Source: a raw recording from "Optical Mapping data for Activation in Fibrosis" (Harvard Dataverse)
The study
Voltage-dye optical mapping of paced atria from 7 animals, 3 control and 4 with a history of persistent atrial fibrillation, each paced from four sites, to record electrical activation.

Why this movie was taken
It is one recording of that collection: control animal G19009, epicardium of the left atrial roof of an isolated, perfused goat heart, stained with di-4-ANEPPS, with blebbistatin to suppress contraction. It is paced from the "top" electrode (aortic side; this may not be the top of the screen) with an S1 train every 500-600 ms, then one premature S2. Stimulus instants are not given. The authors' analysis windows, from movie start, are 16-216 ms (last S1 beat) and 216-366 ms (S2 beat); the listed 160 ms coupling is unverified. Left: raw fluorescence. Right: same field, -dF/F against the first 40 ms, black -0.4% to white 3.7%, brighter = depolarised, Gaussian-smoothed, fixed contrast. Dim areas are noisy; drift and motion are uncorrected. Field 17 x 17 mm, 85 µm per movie pixel. 500 frames, 2.00 ms each, are a 1 s excerpt (3.234-4.234 s of 10 s). Nobody chose it for what it shows.

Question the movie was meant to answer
When and where does the mapped tissue depolarise and recover around the last S1 and the S2 stimulus, and does activation differ between them?

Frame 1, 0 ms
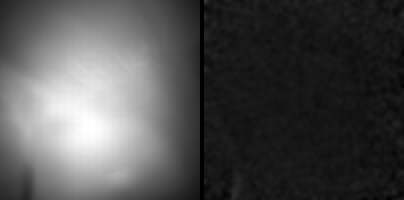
The left atrial roof is a thin sheet of atrial myocytes joined by gap junctions, so one excited region depolarises its neighbours and a wave crosses the wall. In atrial myocytes generally, sodium current drives the upstroke, calcium current sustains a short plateau, and potassium currents restore rest; until enough sodium channels recover, the cell is refractory. Here di-4-ANEPPS in the membranes reports that voltage, while blebbistatin uncouples it from contraction so the wall stays nearly still. The signal pools many cells within some depth of the epicardium, so it will show tissue activation rather than single-cell action potentials.

The pacing train sets a regular rhythm, and the premature S2 then asks how this control atrium conducts when it has had little time to recover: probably more slowly, with a shorter action potential, or not at all where tissue is still refractory.

At present the myocytes appear to be at rest between beats: the voltage map is uniformly near zero, with no front or depolarised patch anywhere, the close-up included. Because this moment belongs to the baseline itself, that flatness supports diastole but cannot prove it. The raw fluorescence is uneven, probably from illumination, dye loading and curvature, and says nothing about voltage; the weakly fluorescent margins will give the least reliable signals.

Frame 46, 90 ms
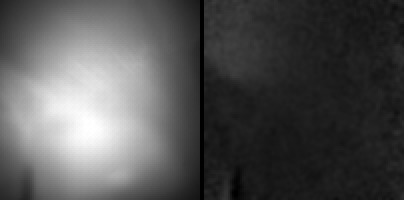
The atrial myocytes stay at rest until at least 76 ms, then a group near one corner of the field begins to depolarise, probably the arrival of the last S1 beat. Because the voltage map stays flat well past the 40 ms reference, diastole is now better supported than it was from the baseline alone.

By 90 ms, di-4-ANEPPS reports weak depolarisation across roughly 6 mm of tissue, while the rest of the roof is still near rest. Such a broad, low signal suggests many cells early in their upstroke; pooling across depth and smoothing would blur a sharper front. Sodium current is probably driving it, with gap-junction current bringing neighbours toward threshold. The patch ends along an oblique edge also seen in the raw fluorescence, so a fold or muscle-bundle boundary may shape the spread, though one moment cannot show slowed conduction. The pacing site could lie near or beyond this corner.

The paired bright and dark streaks at the opposite margin are probably motion at an object's edge, not activation.

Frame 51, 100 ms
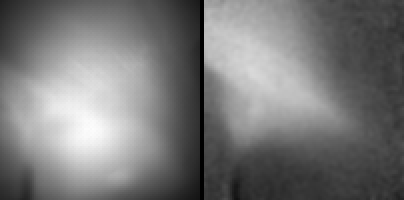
The S1 impulse now sweeps into the roof from the corner where it appeared, as depolarised myocytes pass current through gap junctions and recruit sodium channels ahead. Between 94 and 100 ms its tip advances about 7 mm along an oblique band, an apparent 1 m/s or slightly more. That suits fast conduction along an aligned atrial bundle, although fibre direction is not visible and deeper activation surfacing could inflate the speed. The band also widens sideways, apparently more slowly, while its signal keeps climbing as more of the pooled cells complete their upstrokes.

The oblique edge stays sharp and fixed, and depolarisation spreads past its inner end toward the opposite margin. This strengthens the idea of a structural boundary: tissue behind it lags, but delayed conduction, block and a fold separating two surfaces remain possible.

Even distant tissue brightens weakly without a front, probably from scattered light, a shared intensity shift or early deep activation, so I would not call it activated yet.

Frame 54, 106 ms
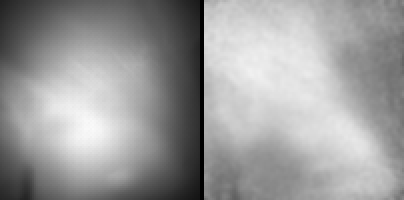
The S1 wave now takes over most of the roof. The myocytes of the oblique band pass excitation on to the far corner, its tip advancing roughly 6 mm in 6 ms, 1 m/s or slightly more. The flank toward the weakly fluorescent side looks slow, but its signal is only about two-thirds as tall. Judged by each site reaching half of its own peak, this flank is crossed at about 0.85 m/s and nearly all of it has passed that point by 104 ms. Conduction is therefore only mildly faster along the band, as aligned fibres would allow, although an oblique arrival or deep activation could give the same bias.

Tissue behind the oblique boundary depolarises by 104-106 ms and the edge nearly disappears, so lasting block there is now unlikely. It reaches half its peak 6-7 ms after the strip in front of it, and most of that delay falls within 2 mm, which fits a local slow zone or a detour around a fold.

A pocket at the margin beyond the band is among the last to activate, with depolarised tissue closing on it from two sides. Early or deep upstrokes and scattered light blur the local times there. No region shows recovery yet.

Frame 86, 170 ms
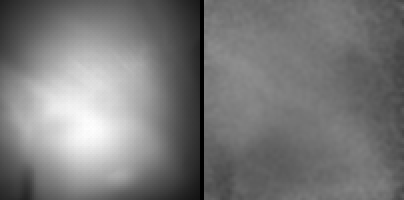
The atrial myocytes finish S1 activation and begin repolarising together. Every part of the roof has reached its own peak by about 114 ms; the di-4-ANEPPS signal then falls across the roof, slowly at first and roughly twice as fast from about 148 ms. That shape suits a sloping atrial plateau, as calcium current wanes, giving way to faster potassium-driven repolarisation, although uncorrected motion or drift could distort it.

No sharp recovery wave crosses the field. Half-activation spread over only about 9-10 ms, so gradual recovery overlaps everywhere, and gap-junction coupling probably evens out differences between neighbours. Tissue along and behind the oblique boundary nevertheless keeps slightly more of its signal than the middle of the roof.

The margin pocket that lagged now completes its upstroke: it reaches its own peak by about 110 ms, only 2-4 ms after its neighbours, but at about two-thirds of their height. It is thus both among the last to activate and weak in signal, and the flank's dimness likewise reflects small amplitude rather than missing activation.

Central tissue at 170 ms still keeps half its peak signal, so repolarisation is incomplete and excitability has probably not fully returned. No second wave has appeared.

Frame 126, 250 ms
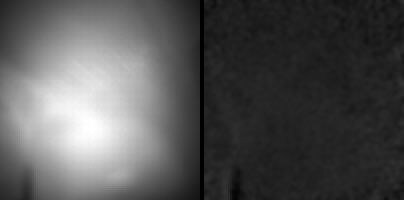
The atrial myocytes complete S1 repolarisation and settle toward rest. Central di-4-ANEPPS signal drops steeply until about 196 ms, then eases into a tail, from half of peak at 170 ms to roughly a tenth by 224-232 ms and close to baseline by 250 ms. This fits potassium currents losing driving force as voltage nears rest, with inward rectifier current probably holding it there. The action potential thus lasts about 72 ms to half and 130 ms to a tenth of its peak locally, plausible for atrium, although drift could alter the tail.

A faint gradient persists: around 196-210 ms, tissue behind the oblique boundary stays slightly more depolarised than tissue at the entry corner. Activation order alone does not explain it. The far corner, activated last, reached half-recovery among the first, whereas the entry strip and the tissue behind the boundary had the longest action potentials, about 77-80 ms to half-recovery against 63-65 ms at the far corner. Regional differences in repolarising currents could produce this, though slight motion could mimic it.

Sodium channels are probably regaining availability. No S2 front is visible 34 ms into its analysis window; that does not show block, since S1 also appeared well after its window opened.

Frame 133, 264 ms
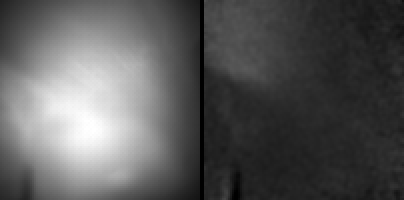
The left atrial roof is excitable again: myocytes in the S1 entry corner start a second depolarisation, probably the premature S2 response. The roof stays near baseline through 256 ms, di-4-ANEPPS signal rises barely at 260 ms, and by 264 ms a patch 6-7 mm long is weakly depolarised. Enough sodium channels there have evidently recovered, although the S1 tail ended only shortly before. The patch brightens almost as a whole, as at S1 arrival, so direction and speed cannot yet be read.

The patch stops at the same oblique edge. Since S1 met it after a long rest, a structural boundary explains it better than S2 refractoriness alone, though slightly later recovery behind it could add delay.

Similar stages of arrival lie about 174 ms apart (90 and 264 ms). If the unverified 160 ms coupling is right, S2 probably reached the field some 14 ms late, through slower conduction or capture delay near the electrode.

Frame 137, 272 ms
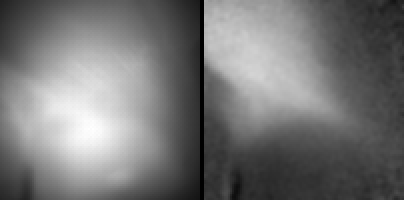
The premature S2 now propagates through the left atrial roof: myocytes along the oblique band have recovered enough sodium current to relay it. At 266-268 ms di-4-ANEPPS signal is strongest in a strip beside the oblique boundary, which then brightens and lengthens. Its tip advances roughly 6-7 mm by 272 ms, again about 1 m/s, while the wave moves toward the flank at about 0.7 m/s, somewhat below the 0.85 m/s of S1. The mild direction bias seen in S1 is thus preserved, as expected if fibre layout or structure sets it.

Little slowing along the band is evident, within 2 ms sampling. If the 160 ms coupling is right, most of the extra delay therefore probably arose before the impulse entered the field, near the electrode or en route.

From 268 ms depolarisation also appears past the boundary's inner end, forming a second prong, while tissue directly behind the boundary and between the prongs lags. This favours a structural detour, although the prong brightens largely in place, so deep activation surfacing remains possible.

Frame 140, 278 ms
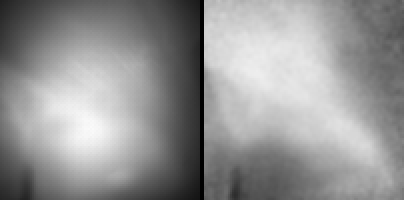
The premature S2 now captures most of the roof, so the myocytes along its main path are no longer refractory. The oblique band relays excitation to the far corner at 1 m/s or slightly more; strip to band end takes about 9 ms, the same as in S1. Away from the band, S2 is slightly slower. The wave crosses toward the weakly fluorescent flank at about 0.7 rather than 0.85 m/s, tissue behind the oblique boundary follows the strip by about 8 ms rather than 6-7, and the margin pocket is only about half depolarised at 278 ms, 12 ms after the strip against 10 ms for S1. Half-activation spreads over about 10.5 ms instead of 9. Each difference is within one frame or so, but they point the same way. In human atrial extrasystoles conduction slows mainly across the fibres (PMC7074567), and incompletely recovered sodium current could do the same here; a slightly different entry would also shift these times.

Tissue between the two prongs fills in, and by 276-278 ms di-4-ANEPPS also reports depolarisation behind the boundary, whose contrast fades. As in S1, delay or a detour fits better than lasting block. The pocket's recurrence as a late, small signal favours a fixed property over S2 refractoriness. Repolarisation is not yet visible.

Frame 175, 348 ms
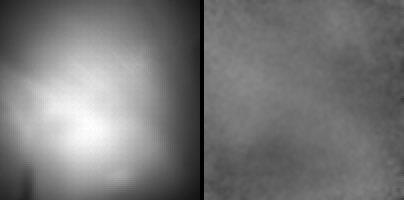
The atrial myocytes complete S2 activation and then repolarise almost together. The weakly fluorescent flank and the margin pocket reach their own peaks by about 286 ms, so the pocket again activates late and gives a smaller signal, though scattered light may contribute.

Central di-4-ANEPPS signal falls little until about 302-312 ms, then two to three times faster, again fitting waning calcium current giving way to potassium-driven repolarisation. At 348 ms nearly half of peak remains, 66 ms after the central peak; S1 kept half at 62 ms. Half-recovery comes about 72 ms after local activation, against 69 ms in S1, so the premature beat is not shortened at this level and may be slightly longer. Drift and residual repolarisation from S1 limit such small differences.

A faint gradient returns: tissue beside and behind the oblique boundary stays slightly more depolarised than the rest, while the far corner, although activated late, does not. As in S1, this fits a regional difference in action-potential duration better than activation order alone, although motion could contribute. No new wavefront appears, and repolarisation remains incomplete.

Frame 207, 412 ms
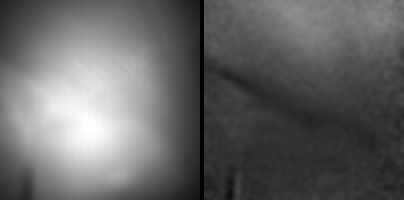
The left atrial roof nearly finishes S2 repolarisation, and then its myocytes are excited a third time. Central di-4-ANEPPS signal falls steeply until about 370 ms and reaches a tenth of peak by about 390 ms, some 122 ms after the local upstroke; S1 took about 134 ms, so only the late phase looks shorter. Tissue behind the oblique boundary still holds nearly a fifth of its peak when the next impulse starts.

That impulse first shows at about 404 ms, well outside the authors' S2 window. It rises along the margin several millimetres from the boundary, and earliest at the corner where this margin meets the weakly fluorescent flank, which passes half its peak by about 408 ms. S1 and S2 reached that corner late, so this impulse enters by another route. The corner is re-excited only about 131 ms after its S2 activation, while other tissue is still completing repolarisation; sodium channels there have evidently recovered enough. A spontaneous or re-entrant beat following S2, or another stimulus, is possible; one moment cannot decide.

The dark line growing along the boundary from about 370 ms is probably residual contraction shifting a physical edge, not hyperpolarisation. It supports a fold there, and suggests motion contributed to the recovery gradient I described.

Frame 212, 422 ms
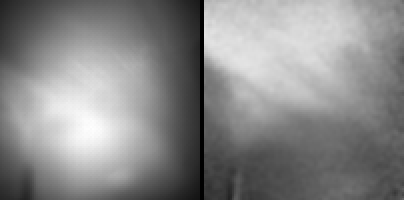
The third impulse now spreads through the roof from the margin. The corner next to the weakly fluorescent flank leads at about 408 ms, the rest of this margin reaches half its peak by 411-412 ms, and the wave then moves toward the oblique band at roughly 1 m/s. The flank, last in S1 and S2, is now early and about 80-90% depolarised by 422 ms, even though its small signal keeps it dim. From 416 ms the familiar strip beside the boundary brightens with a steep upstroke, about 8 ms after the corner, and the gap between them fills by 420-422 ms. The strip reaches half its peak only about 1 ms before the tissue just in front of it, so a second input, deep activation surfacing or a fast bundle is possible but not firmly shown.

The strip's tip then advances roughly 6-7 mm in 6 ms, again near 1 m/s. Because the oncoming wave moves at a similar apparent speed, this beat gives little support for a direction bias. Depolarisation again passes the boundary's inner end as tissue directly behind its outer part lags, and the far half of the roof trails.

This altered sequence makes a plain repeat of the same stimulus less likely and fits an ectopic or re-entrant beat, but no circuit is visible in this field.

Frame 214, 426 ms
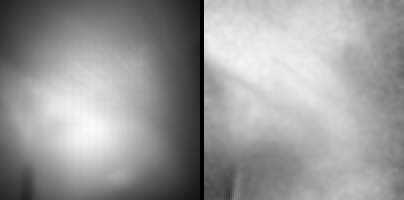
The third impulse takes over most of the roof, and its late stage looks like S1 and S2 although the order differs. The weakly fluorescent flank gains little now because its myocytes are already more than 90% depolarised; it activated early this time and looks dim only because its signal is small. Persistent dimness there therefore says nothing about a direction bias shared by the three beats. Fine streaks roughly parallel to the band could mark muscle bundles, though surface folds or vessels could look alike.

The bright tip along the band advances roughly 4 mm in 4 ms, but tissue at the far margin brightens by 424 ms, before the gap between it and the band fills at 426 ms. The far part of the band is thus approached from both sides and is among the last to activate. A deep layer surfacing or a route outside the field could supply the far margin, so the tip speed may be inflated.

Behind the oblique boundary di-4-ANEPPS signal also rises, again favouring delay over lasting block. The same margin pocket trails, at about two-thirds of its own peak with depolarised tissue on both sides, so it activates late as well as weakly. Nothing here reveals the beat's origin.

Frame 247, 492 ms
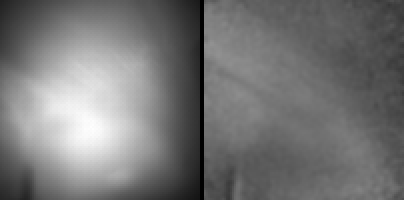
The atrial myocytes complete the third activation and then repolarise together, much as after S1 and S2. By 436 ms tissue behind the oblique boundary has caught up and the far corner is strongly depolarised, so delay rather than block again fits. A dim patch near the opposite margin also peaks but never matches its neighbours, suggesting late activation plus a smaller signal.

Central di-4-ANEPPS signal falls slowly until about 460 ms, then two to three times faster, probably as potassium currents overtake waning calcium current. Nearly half of the central peak remains at 492 ms, 62 ms after that peak, as in S1. Half-recovery comes about 70 ms after local activation, so another early excitation has not obviously shortened the action potential to this level.

The margin that led this beat recovers ahead of the band, boundary tissue and far corner: its half-recovery comes at about 482 ms, against 492-496 ms at the strip and behind the boundary. This is consistent with recovery following activation order. However, the boundary region also recovered last after S1 and S2, when activation came from its own side, so regional differences contribute, and the boundary's dark line, back by 480 ms, means motion may too. No fourth front appears yet.

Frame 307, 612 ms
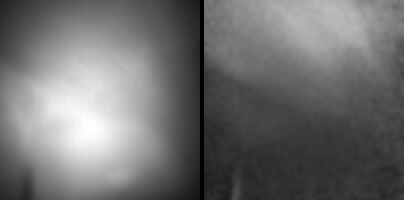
The atrial myocytes finish the third beat, rest, and are then excited a fourth time. Central di-4-ANEPPS signal falls to roughly a tenth of its peak by 532 ms, about 114 ms after its local upstroke, and is near baseline by 552 ms. S1 took about 134 ms and S2 about 122 ms by the same measure, so the tail of repolarisation shortens in these early beats although the time to half-recovery hardly changes; drift could contribute. Tissue behind the oblique boundary again recovers slightly last. The boundary's dark line outlasts repolarisation and fades by 592 ms, as expected of slow mechanical relaxation at a fold rather than voltage.

The roof stays quiet until about 598 ms, so sodium channels have had time to recover. The corner between the leading margin and the weakly fluorescent flank then depolarises first, passing half its peak at about 602 ms, and by 612 ms the margin is strongly depolarised, with a tongue reaching inward, while tissue behind the boundary lags. This repeats the third beat's entry rather than that of S1 or S2, suggesting a shared source or route. The gap of about 195 ms is far shorter than the S1 interval, favouring ectopic or re-entrant activity over resumed S1 pacing, although other stimuli cannot be excluded.

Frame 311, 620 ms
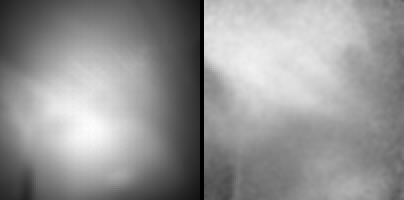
The fourth impulse repeats the third beat's sequence, so the two probably share a route into the roof. The corner beside the weakly fluorescent flank led, the margin followed, myocytes beside the oblique boundary form a bright strip by 614 ms, about 11 ms after the corner, and the gap between them fills by 618 ms. The strip's tip then advances 6 mm or more by 618-620 ms, at an apparent speed somewhat above 1 m/s, while tissue behind the boundary's outer part lags and excitation passes its inner end.

The far margin depolarises separately at 618-620 ms, with less excited tissue still between it and the band. It reaches half its peak about 5 ms after the strip, against 6-7 ms in the third beat, so a deep layer or an outside route probably delivers this input, with similar timing in both beats.

Strip to strip, S2 to third took about 150 ms and third to fourth about 197 ms. This lengthening fits slowing re-entry or irregular ectopic firing, but no circuit is visible, so the source remains undecided.

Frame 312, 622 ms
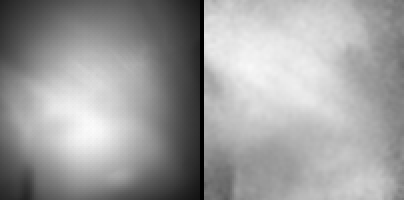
The fourth impulse now recruits the last large gap in the roof, the tissue between the oblique band and the far margin. The two excited areas join across it, and by 622 ms only a faint remnant of the gap is left: these myocytes pass half their peak at about 620 ms, later than tissue on either side. If the two areas are separate fronts, they should extinguish each other there, because the myocytes behind each are refractory.

The di-4-ANEPPS signal rises across several millimetres of the gap almost at once, whereas a front at 1 m/s would cover only 2 mm in this interval. Activation surfacing from deeper layers, or input from outside the field, therefore probably contributes, helped by scattered light and smoothing. The band's tip itself advances only about 1.5-2 mm, in line with earlier beats.

Behind the oblique boundary the signal also climbs, again delay rather than block. The weakly fluorescent flank is already more than 90% depolarised, having activated early, and the patch toward the streaked margin is nearly so; both look dim because their signals are small. The gap fills about 7 ms after the strip activated, against 8 ms in the third beat, so the sequences remain similar; the source stays unresolved.

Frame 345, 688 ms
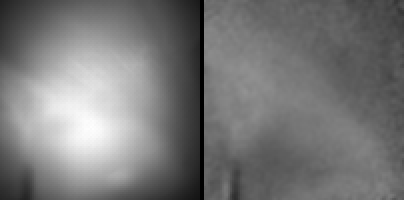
The atrial myocytes complete the fourth activation and then repolarise with much the same time course as before. By about 626 ms the impulse has filled the far corner, where the band's end is strongly depolarised, and tissue behind the oblique boundary has caught up, again delay rather than block.

Central di-4-ANEPPS signal falls gently until about 656 ms, then roughly twice as fast, probably as potassium currents outweigh fading calcium current. Nearly half of peak remains at 688 ms, 64 ms after the central peak. The longer rest before this beat therefore brings no obvious lengthening of this phase, within the limits of drift: half-recovery comes about 72 ms after local activation, against 70 ms in the third beat.

The leading margin recovers ahead of the band, far corner and boundary tissue, consistent with activation order. The patch near the streaked margin stays dim after its neighbours peak, so small amplitude matters more there than lateness. The streaks reverse contrast by 676-688 ms, probably residual contraction lagging the voltage change. No fifth front appears.

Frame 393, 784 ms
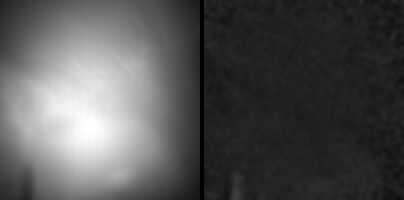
The atrial myocytes complete fourth-beat repolarisation and return to diastole. The di-4-ANEPPS signal falls steeply from 688 to about 720 ms, then tails off: centrally it is near a seventh of peak by 736 ms, a tenth by about 746 ms, some 130 ms after the local upstroke, and close to baseline from 752 ms. The four beats thus differ little to half-recovery, about 70-76 ms, but the time to a tenth of peak was shorter after the shorter intervals: about 134, 122, 114 and 130 ms in order. Incomplete recovery of calcium current, or potassium current left partly activated, could shorten late repolarisation in early beats, though drift and motion affect the tail most.

Tissue behind the oblique boundary again recovers slightly after the leading margin and weakly fluorescent flank. The boundary's faint dark line at 752-768 ms and the streaks' second contrast reversal, by 752 ms, occur once voltage has nearly settled, so relaxing residual contraction explains them better.

The roof stays quiet to 784 ms, about 170 ms after the fourth beat's strip appeared. That already exceeds the S2-to-third interval but not the following interval of about 197 ms, so it cannot show whether the repetitive activity has ended.

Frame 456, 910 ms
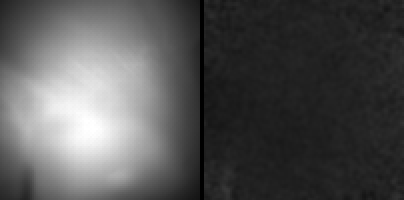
The atrial myocytes stay in diastole throughout, so the run of extra beats has stopped, at least in this roof. Di-4-ANEPPS signal stays near baseline to 910 ms, some 296 ms after the fourth beat's strip appeared, well beyond the earlier 150 and 198 ms intervals. Because each action potential lasted over 100 ms, a whole beat could hardly have passed unnoticed here.

Inward rectifier current is probably holding the membrane near rest, and sodium channels have probably recovered; silence therefore suggests no impulse arrives rather than local refractoriness. Re-entry that ended, a focus that stopped firing or block outside the field would all look like this. The slight brightening in the weakly fluorescent flank around 848-888 ms has no front and is probably drift or motion.

The marginal streaks return at 826-868 ms without any beat here, so my earlier attribution to residual contraction of this tissue is weakened; movement transmitted from elsewhere in the heart or from perfusion may contribute.

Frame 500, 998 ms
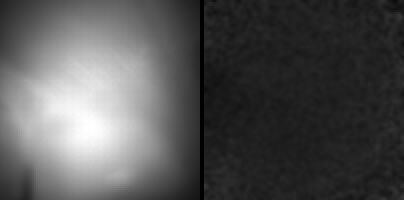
The left atrial roof remains in diastole to the end of the recording. The di-4-ANEPPS signal shows no front up to 998 ms, about 384 ms after the fourth beat's strip appeared, nearly twice the longest interval between the extra beats. The run has therefore probably ended, although what drove it and why it stopped are still unknown. The marginal streaks linger to about 954 ms and then fade without any beat, again fitting passive movement.

I should soften one argument: the fourth beat came about 520 ms after S1, within the 500-600 ms pacing range, so a stimulus clock running on from S1 could have triggered it. Its third-beat-like entry argues against that, as does another control animal of this collection, whose roof fell silent for more than 650 ms after S2; the silence here cannot test it, since the next such stimulus would fall after the recording.

Overall, S1 and S2 crossed this control roof by similar routes and at similar speed along the band, with S2 slightly slower away from it and no shortening to half-recovery. Activation differed much more clearly in the two later beats.

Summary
The left atrial roof conducts as a coupled sheet: sodium current excites each myocyte, gap junctions recruit its neighbours, and potassium currents restore rest. Four beats crossed it. The presumed S1 response appeared at about 90 ms, beside an oblique boundary, and ran along a band at 1 m/s or slightly more, spreading toward its flank at about 0.85 m/s. Tissue behind the boundary followed 6-7 ms later. Recovery was nearly synchronous and close to complete by 250 ms. The presumed S2 response appeared by 264 ms, followed much the same path, slightly slower off the band, and fell to a tenth of its central peak by about 390 ms.

Two further beats, first visible at about 404 and 598 ms, led from the corner where another margin meets the weakly fluorescent flank; that flank activated early and the band about 8-11 ms after the corner. They recovered near 552 and 752 ms. The roof then stayed in diastole to 998 ms. All four central di-4-ANEPPS responses lasted about 70-76 ms to half-recovery, but 134, 122, 114 and 130 ms to a tenth of peak, the shorter ones following shorter intervals. What drove the extra beats remains unknown.

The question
Partly answered. Depolarisation spread from the entry corner along the band at 90-106 ms for S1 and 264-280 ms for S2, with every region at its own peak by about 114 and 288 ms. Recovery followed at about 148-250 ms and 312-402 ms, latest behind the boundary, where some S2 signal remained when the third beat began. S2 activation closely resembled S1 in entry and in time along the band (about 9 ms), but was modestly slower elsewhere: 0.7 versus 0.85 m/s toward the flank, about 8 versus 6-7 ms to tissue behind the boundary, 12 versus 10 ms to a margin pocket, and about 10.5 versus 9 ms for the whole spread. Slowing mainly across fibres is described for human atrial extrasystoles (PMC7074567), but a slightly shifted entry could contribute. Half-duration did not shorten (about 72 versus 69 ms). Larger differences came in the later beats. Unmarked stimuli prevent measurement of capture delay and leave beat identities inferred; 2 ms sampling, pooled depth and smoothing limit local timing; motion and drift limit recovery maps.

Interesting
First, two extra beats follow S2 in a control atrium, entering from a corner that S1 and S2 reached late. This could be brief re-entry or ectopic firing. I am confident of the beats and their altered sequence, but not of the cause. Of two other control recordings in the collection, one falls silent after S2 and one keeps reactivating, so pacing that simply continues after S2 is an unlikely explanation. The stimulus record, electrograms and wider mapping during repeated S2 trials would decide.

Second, tissue behind the oblique boundary lags in every beat, then activates. A fold or bundle edge may force a detour. The delay is fairly certain, its structural cause moderately so, because a dark line there during recovery suggests motion. In humans the roof has two overlapping muscle layers, sometimes separated by fat (PMC11993803). Pacing from the other sites, motion-corrected ratiometric imaging and fibre histology would test it.

Third, the far margin depolarises before the gap to the band fills in the third and fourth beats (424-426, 618-622 ms). Deep activation may surface there, or a wave may enter from outside. I am moderately sure of the sequence, unsure of the mechanism; simultaneous endocardial and epicardial mapping would help.

Fourth, the boundary region recovers last in all four beats although activation comes from different sides, whereas the far corner, activated late, recovers early after S1 and S2. A regional difference in action-potential duration fits better than activation order alone; motion could mimic it, and motion-corrected maps or microelectrodes would tell.

